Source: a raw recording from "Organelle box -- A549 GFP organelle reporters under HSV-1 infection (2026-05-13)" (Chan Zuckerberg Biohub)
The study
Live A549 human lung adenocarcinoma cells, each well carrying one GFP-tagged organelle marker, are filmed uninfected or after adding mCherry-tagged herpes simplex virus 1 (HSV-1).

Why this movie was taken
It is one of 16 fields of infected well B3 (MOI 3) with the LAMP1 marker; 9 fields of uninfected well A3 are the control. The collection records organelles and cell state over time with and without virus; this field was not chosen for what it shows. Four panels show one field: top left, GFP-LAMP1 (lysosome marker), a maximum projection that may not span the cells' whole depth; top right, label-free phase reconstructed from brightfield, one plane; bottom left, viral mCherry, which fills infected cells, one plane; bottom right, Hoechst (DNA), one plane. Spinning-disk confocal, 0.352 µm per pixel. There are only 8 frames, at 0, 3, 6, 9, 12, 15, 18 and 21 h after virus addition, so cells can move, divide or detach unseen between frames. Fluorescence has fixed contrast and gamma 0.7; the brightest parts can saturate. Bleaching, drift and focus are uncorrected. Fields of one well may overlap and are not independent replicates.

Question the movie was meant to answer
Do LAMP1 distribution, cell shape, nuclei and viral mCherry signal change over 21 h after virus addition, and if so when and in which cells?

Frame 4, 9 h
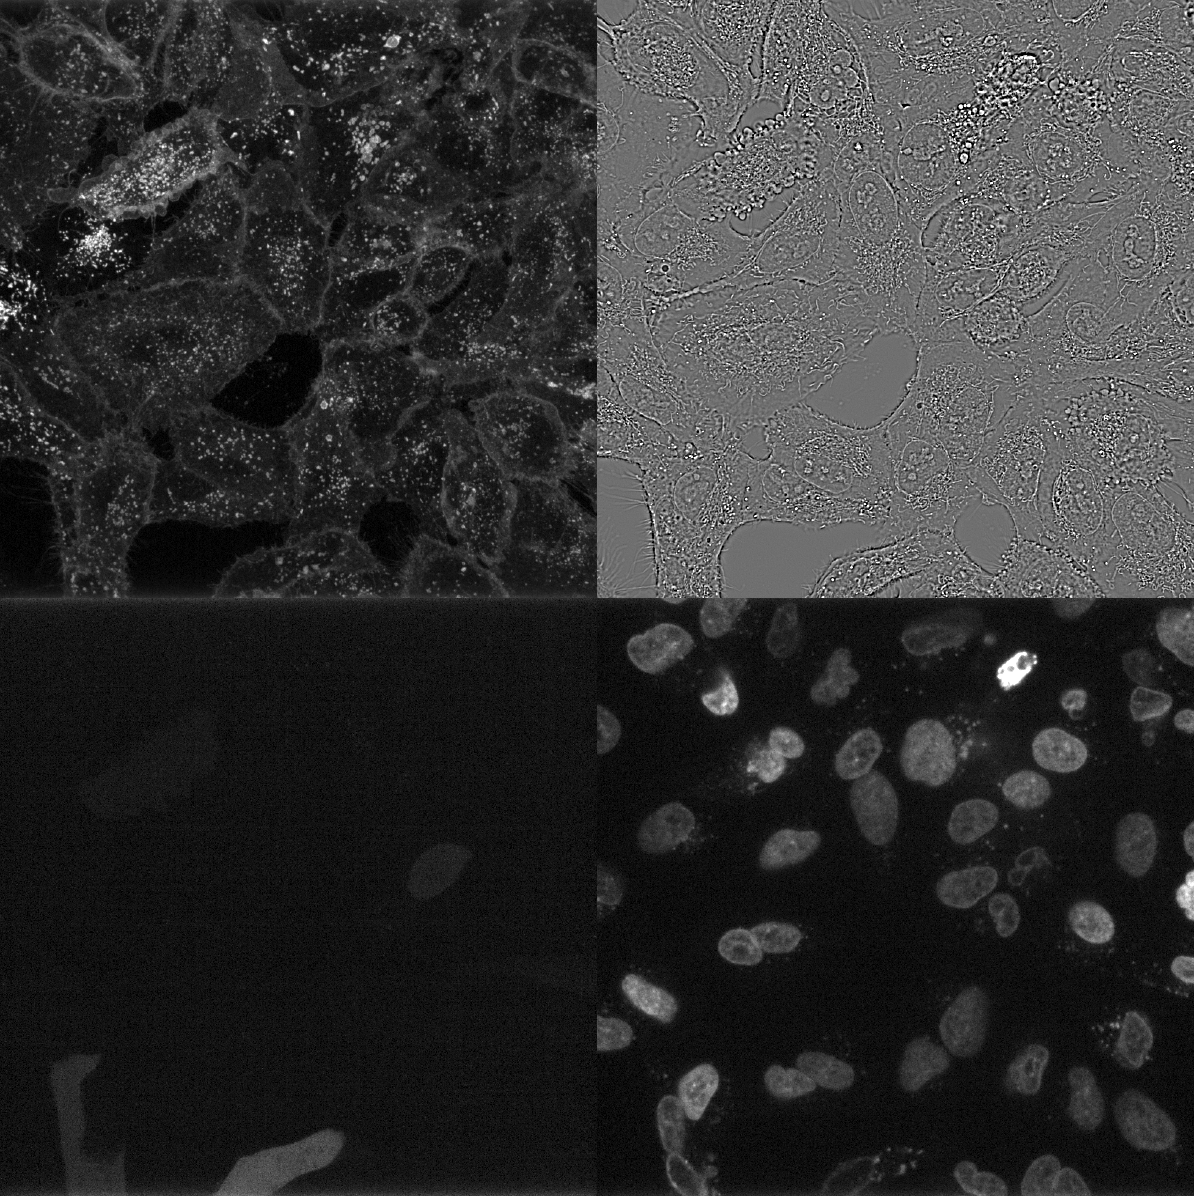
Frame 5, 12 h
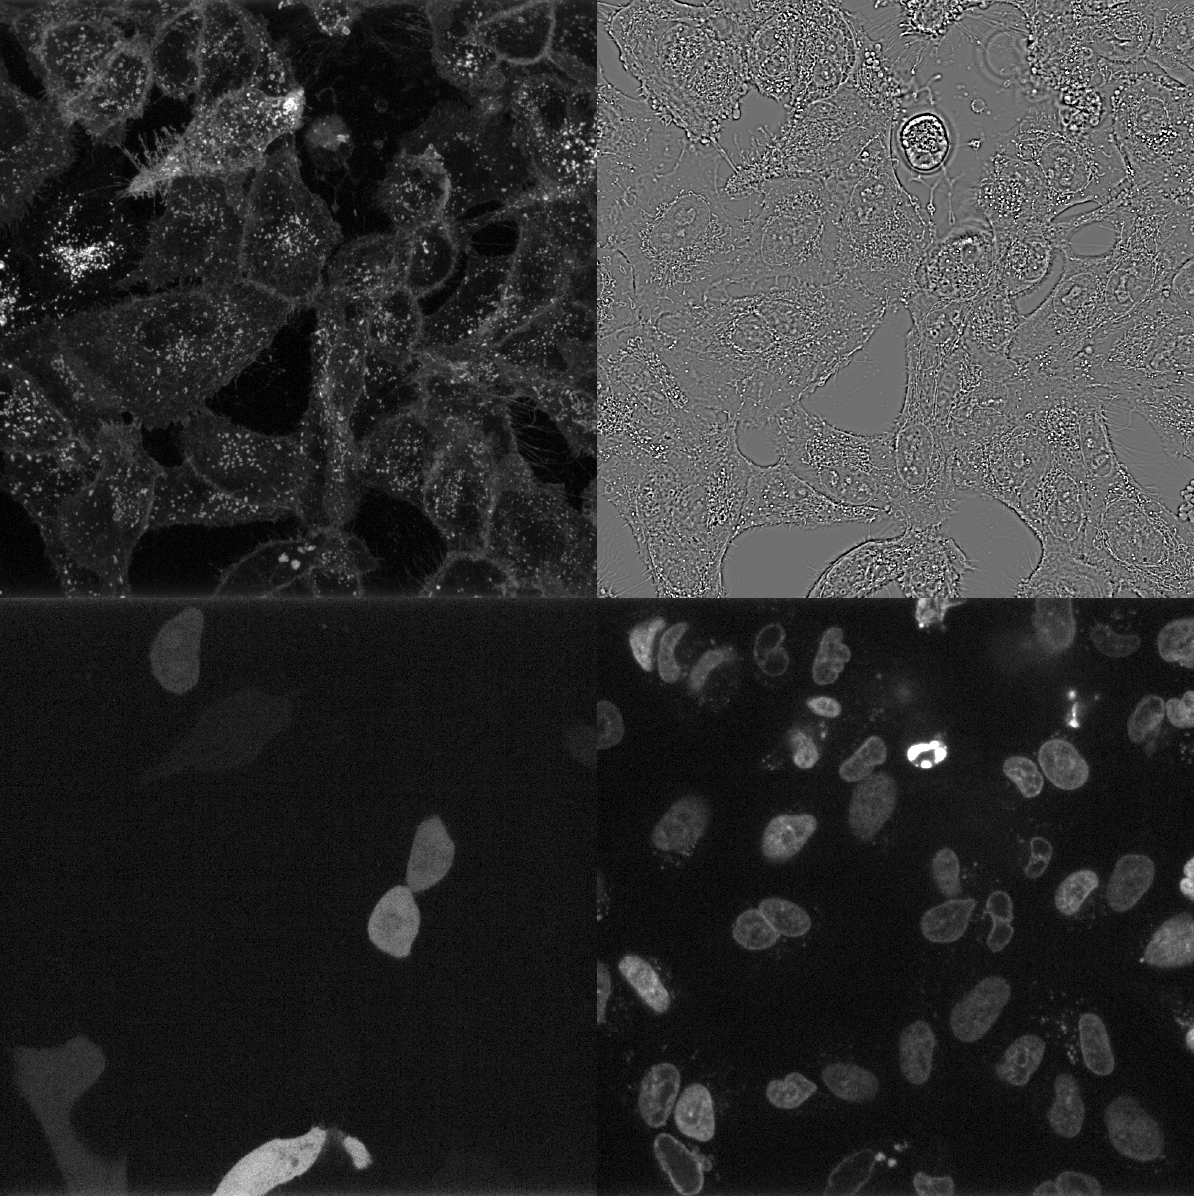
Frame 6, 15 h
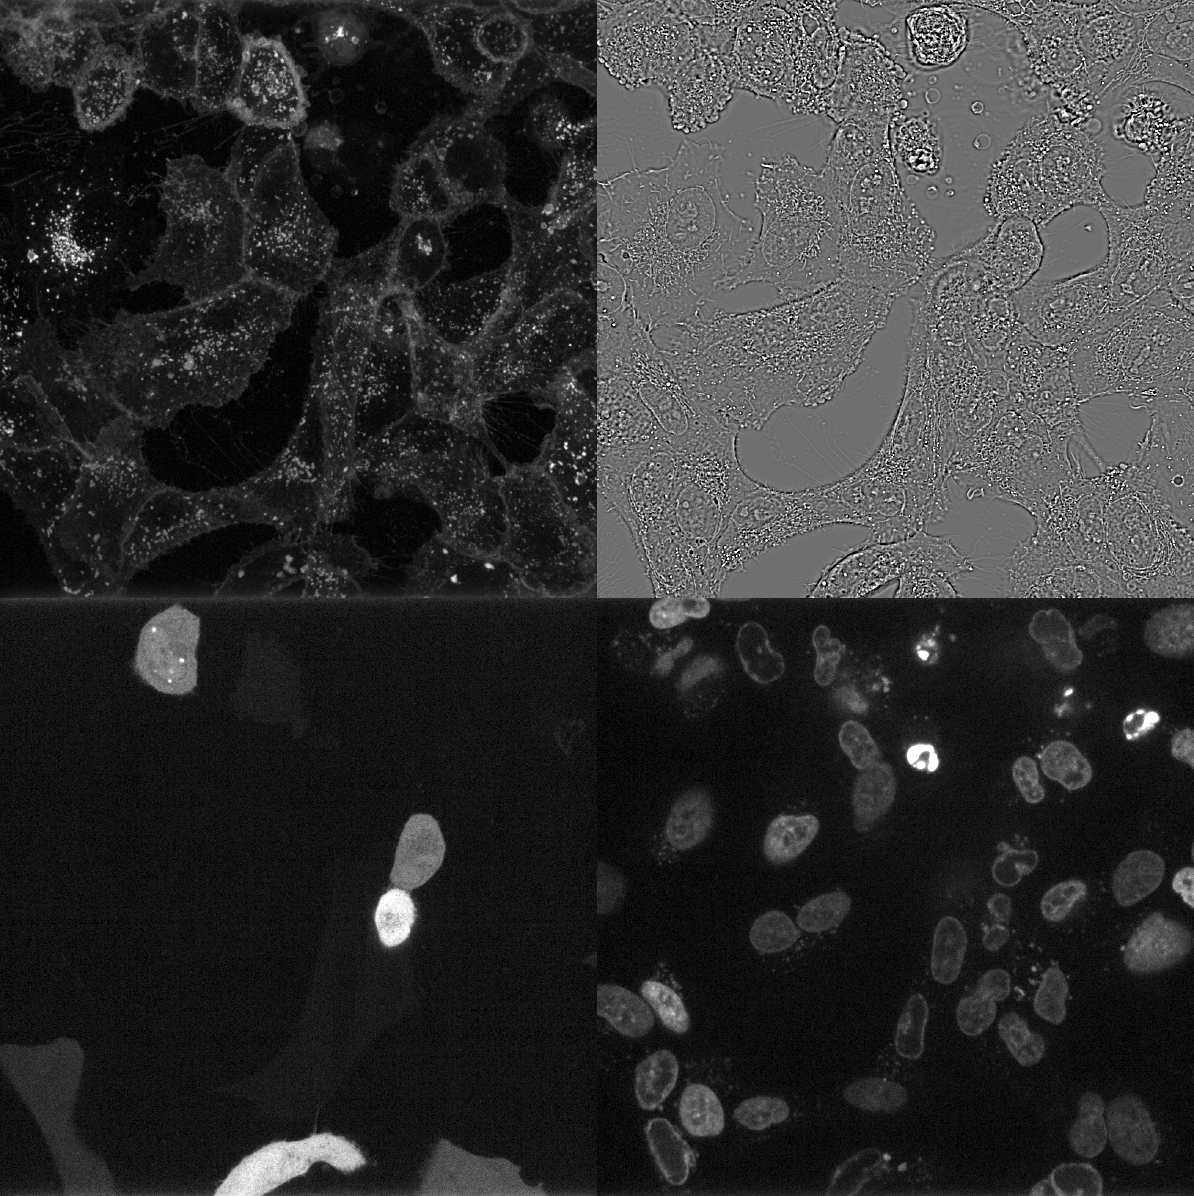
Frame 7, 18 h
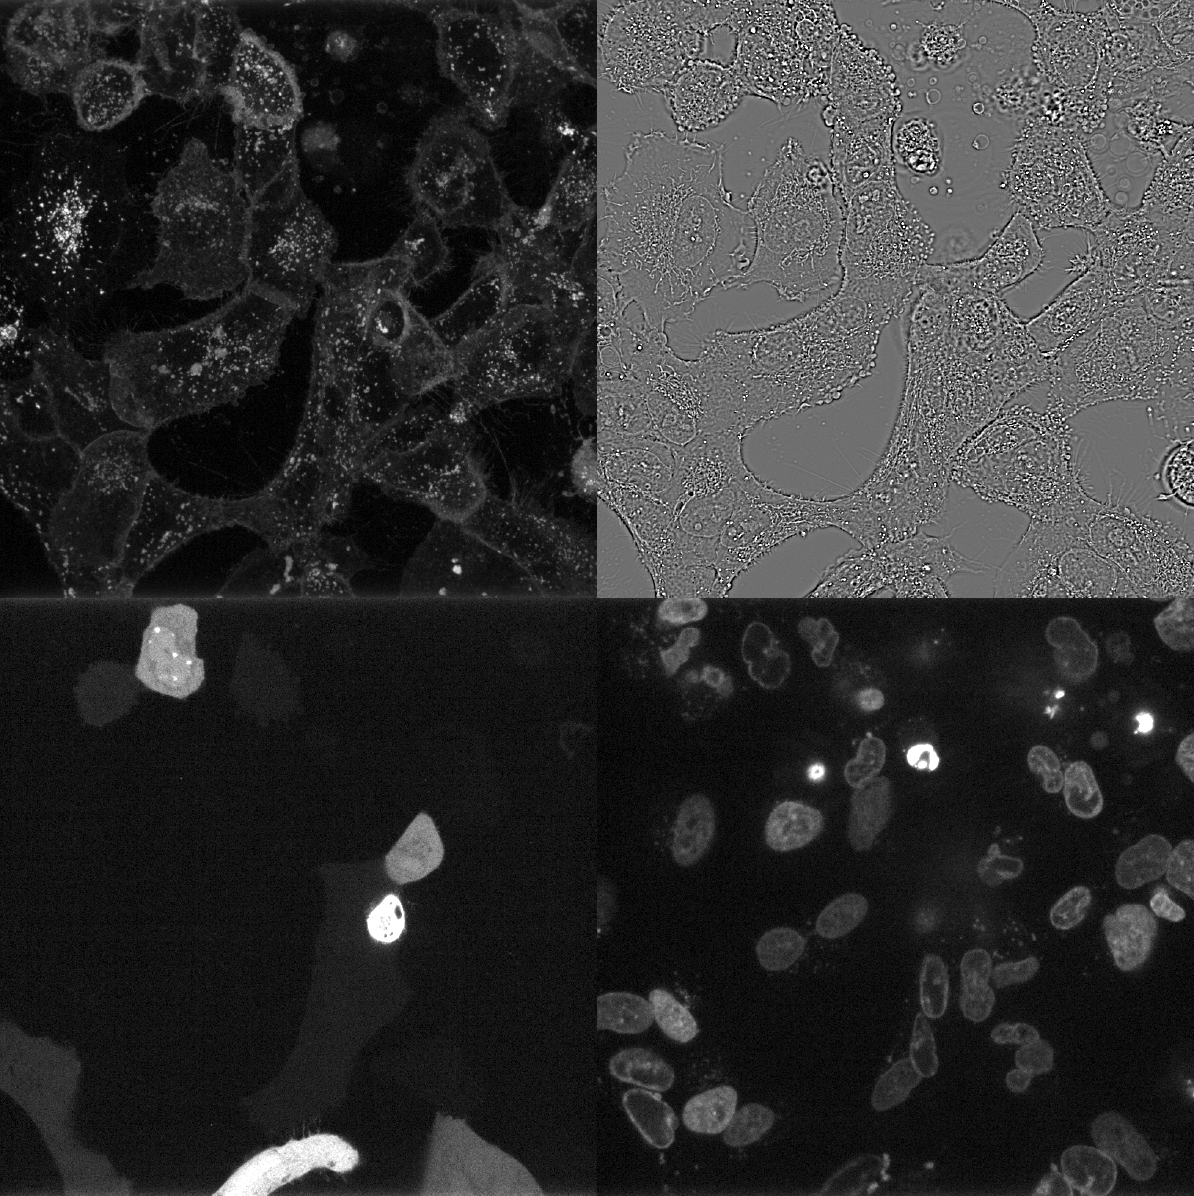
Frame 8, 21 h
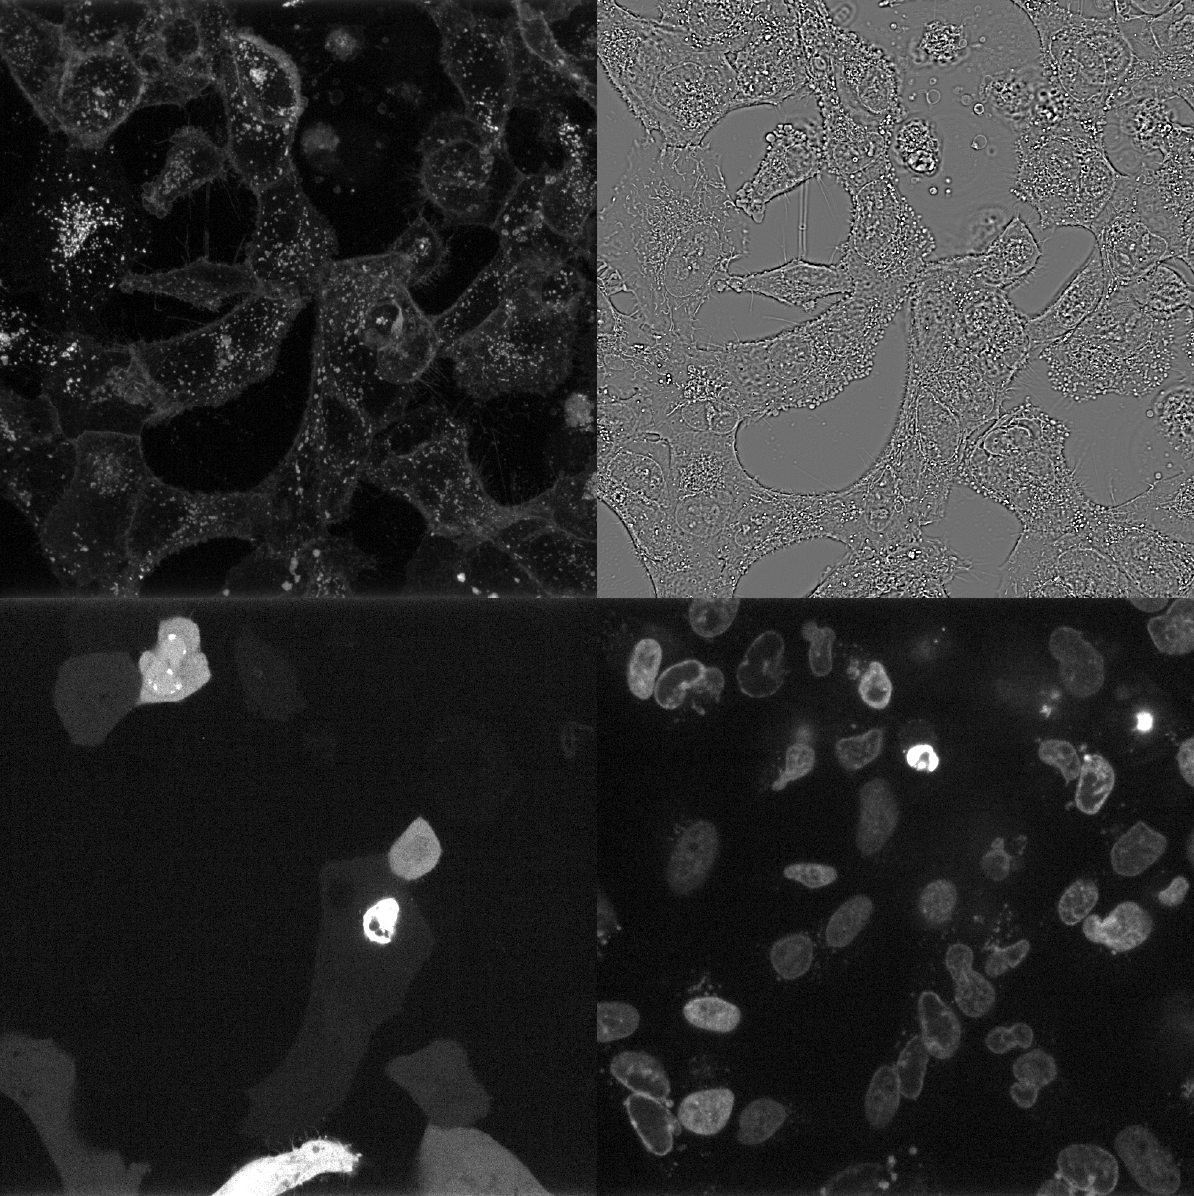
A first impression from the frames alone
Two cells first detected in the same interval diverge: one plateaus while the other climbs to saturation. Seen: both lower cells become visible at 9 h. The bottom-edge cell brightens sharply by 12 h and then saturates. The bottom-left cell stays spread and dim and looks no brighter, perhaps dimmer, at 21 h. Time since onset therefore does not set the amount of viral expression. Inference: infections may split into productive and stalled courses, through genome number, innate response or cell-cycle state. Dilution by spreading and the one-plane view may exaggerate the difference.

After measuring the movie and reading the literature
Some dim virus-infected cells have remodelled nuclei
Of two infected regions first seen glowing in the same 3-hour window, one became at least six times brighter and the other rose by only a third; a nucleus in the dim region still showed the bright DNA rim of advanced herpes infection, as did 4 of 11 other steadily dim cells, while 4 did not and 3 were unclear.

What could not be tested comes first. mCherry is a single slice, so whole-cell amount is unmeasured; no viral protein or progeny was measured; all infected fields are one well.

Two lower regions become mCherry-positive between 6 and 9 h and then diverge. Undoing the display gamma, the bottom-left region holds 138, 162, 170, 175 and 185 units from 9 to 21 h. The bottom-edge cell goes 387, 1322, 1885 and then at least 2350, with negligible clipping until 18 h. The contrast is real. Three details change: the left region brightens by a third rather than dimming; it holds two nuclei at matching mCherry; and the edge cell was already 2.8 times brighter when first caught, so onset is shared only to within three hours. No shift in time maps one curve on the other.

Single-plane excerpting and cell spreading could exaggerate the gap. They are unlikely to create it, because mCherry inside the left nuclei is equally low. Gamma was reversed, and unclipped early frames show the divergence.

Other cells in this well behave similarly. Of 26 infected tracks with at least three positive frames, 11 were flat and dim, 14 climbed and one was intermediate by my cutoffs. Rates spread with intermediates, so two natural classes are not shown. The uninfected field has no mCherry.

Is a plateau a stalled infection? Host DNA is pushed to the nuclear edge as HSV replication compartments enlarge. The lower nucleus of the dim region shows this strongly, rim-to-core 1.9 at 9 h and 3.1 at 21 h, against 1.05-1.15 in the mCherry-negative neighbour at 12-21 h; the upper nucleus shows it weakly. I then scored one frame per tracked cell with labels hidden. Marginated chromatin was found in 4 of 11 plateau cells (4 not, 3 unclear), 10 of 14 climbers (3 not, 1 unclear) and 0 of 8 uninfected nuclei (1 unclear). A low plateau therefore can coexist with advanced nuclear change but does not predict it. That narrows my first reading: the "stalled" course is contradicted for some plateau cells and remains open for others. The cause of the plateau is untested.

The nearest paper opened, PMC5676043, already reports single-cell variation in HSV-1 reporter slope, lag and total, with about 10% of cells slowing or stopping, largely after division. What remains is a small set of plateau cells with marginated chromatin and no division seen at three-hour sampling. This is a new case of a known kind. Replication and late-protein stains in plateau cells, with full-volume mCherry, would decide.

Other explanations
1. Thickness, spreading or one-plane optics as sole cause: about 10%. mCherry within the left nuclei, the thick part of the cell, is equally low (125-175 and 166-199). The full-volume test cannot be run: mCherry is one slice.
2. Different onset inside the 9 h interval: may explain the 2.8x gap at 9 h but not the plateau; under 5%.
3. Gamma, saturation, bleaching: linearised; unclipped to 12 h; climbers in the same frames exclude a global bleach or focus change; under 5%.
4. Division halting expression (PMC5676043): about 10%. The upper nucleus is already single at 6 h, the lower enters from below the frame; 3 h gaps cannot exclude division.
5. Fusion or passive mCherry transfer: about 15%; two nuclei at one level fit sharing, and the unequal margination of the two nuclei also fits an infected cell sharing with a less infected one.
6. Secondary infection: implausible at 9 h for this pair, likely for many 15-18 h onsets.
7. Abortive or stalled infection: open for the 4 of 11 plateau cells without margination; disfavoured for the lower left nucleus.
These are overlapping contributions, not shares of 100%.

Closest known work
PMC5676043 (passages read): nearest. HSV-1 CFP in H1299 cells; single-cell slope (CV 0.74), total (0.88) and lag (0.34) vary; in ~10% of cells expression slows or stops, largely explained by division. Same: variable slope plus plateau. Left as new: no division seen (3 h sampling) and some plateau nuclei marginated.
PMC5671993 (passages read): HSV-1 mCherry (CMV promoter) single-cell traces in Vero at MOI 5; onset spread >3 h.
PMC6570482 (passages read): ICP4-YFP imaging and scRNA-seq; timing and rate vary, most cells express little, rare abortive cells carry the antiviral response. No margination test in the passages read.
PMC12153267 (passages read): progeny needs late-protein expression above a threshold; sorted cells, not tracks.
PMC7948757 (passages read): dual reporter stages infection in single cells.
PMC6832731 (passages read): replication compartment enlargement and chromatin marginalisation are concurrent (6-11.5 h); gives the Hoechst rim its meaning; not compared with reporter brightness in the passages read.
PMC10901367 (opened, no match for my words; abstract only): heterogeneous HSV-1 kinetics in drops.

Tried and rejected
Against my reading: 4 of 11 plateau cells are not marginated and 3 unclear, against 10 of 14 climbers marginated; the upper left nucleus is only mildly marginated; one of the brightest climbers (2266) is scored not marginated; 7 of 141 late mCherry-negative nucleus observations and 1 of 141 control observations exceed the rim cutoff, the control one reaching 3.0, and so does 1 of 184 in infected fields at 0-3 h. Rim versus mCherry among positive nuclei is inconsistent between fields (Spearman 0.32, -0.10, 0.21, 0.71), with B_3_8 positive (p 0.0007, frames not independent).
Limits of the hidden-label scoring: single scorer, last positive frame only, eight or so nuclei already seen in checks, some track points off-centre. The 262-280 plateau cell is scored not marginated at 21 h although it looked rimmed at 12-15 h.
Integrated mCherry rejected: objects cut by the frame, neighbours merge. First edge mask merged with a dim neighbour at 18-21 h and was replaced. Automatic rim index missed border and touching nuclei. The edge nucleus could not be segmented. Some hand-seeded masks merged neighbours (left-up and neighbour at 9 h; o4 plateau 262 at 15-21 h) and are not used. Some track links are wrong.

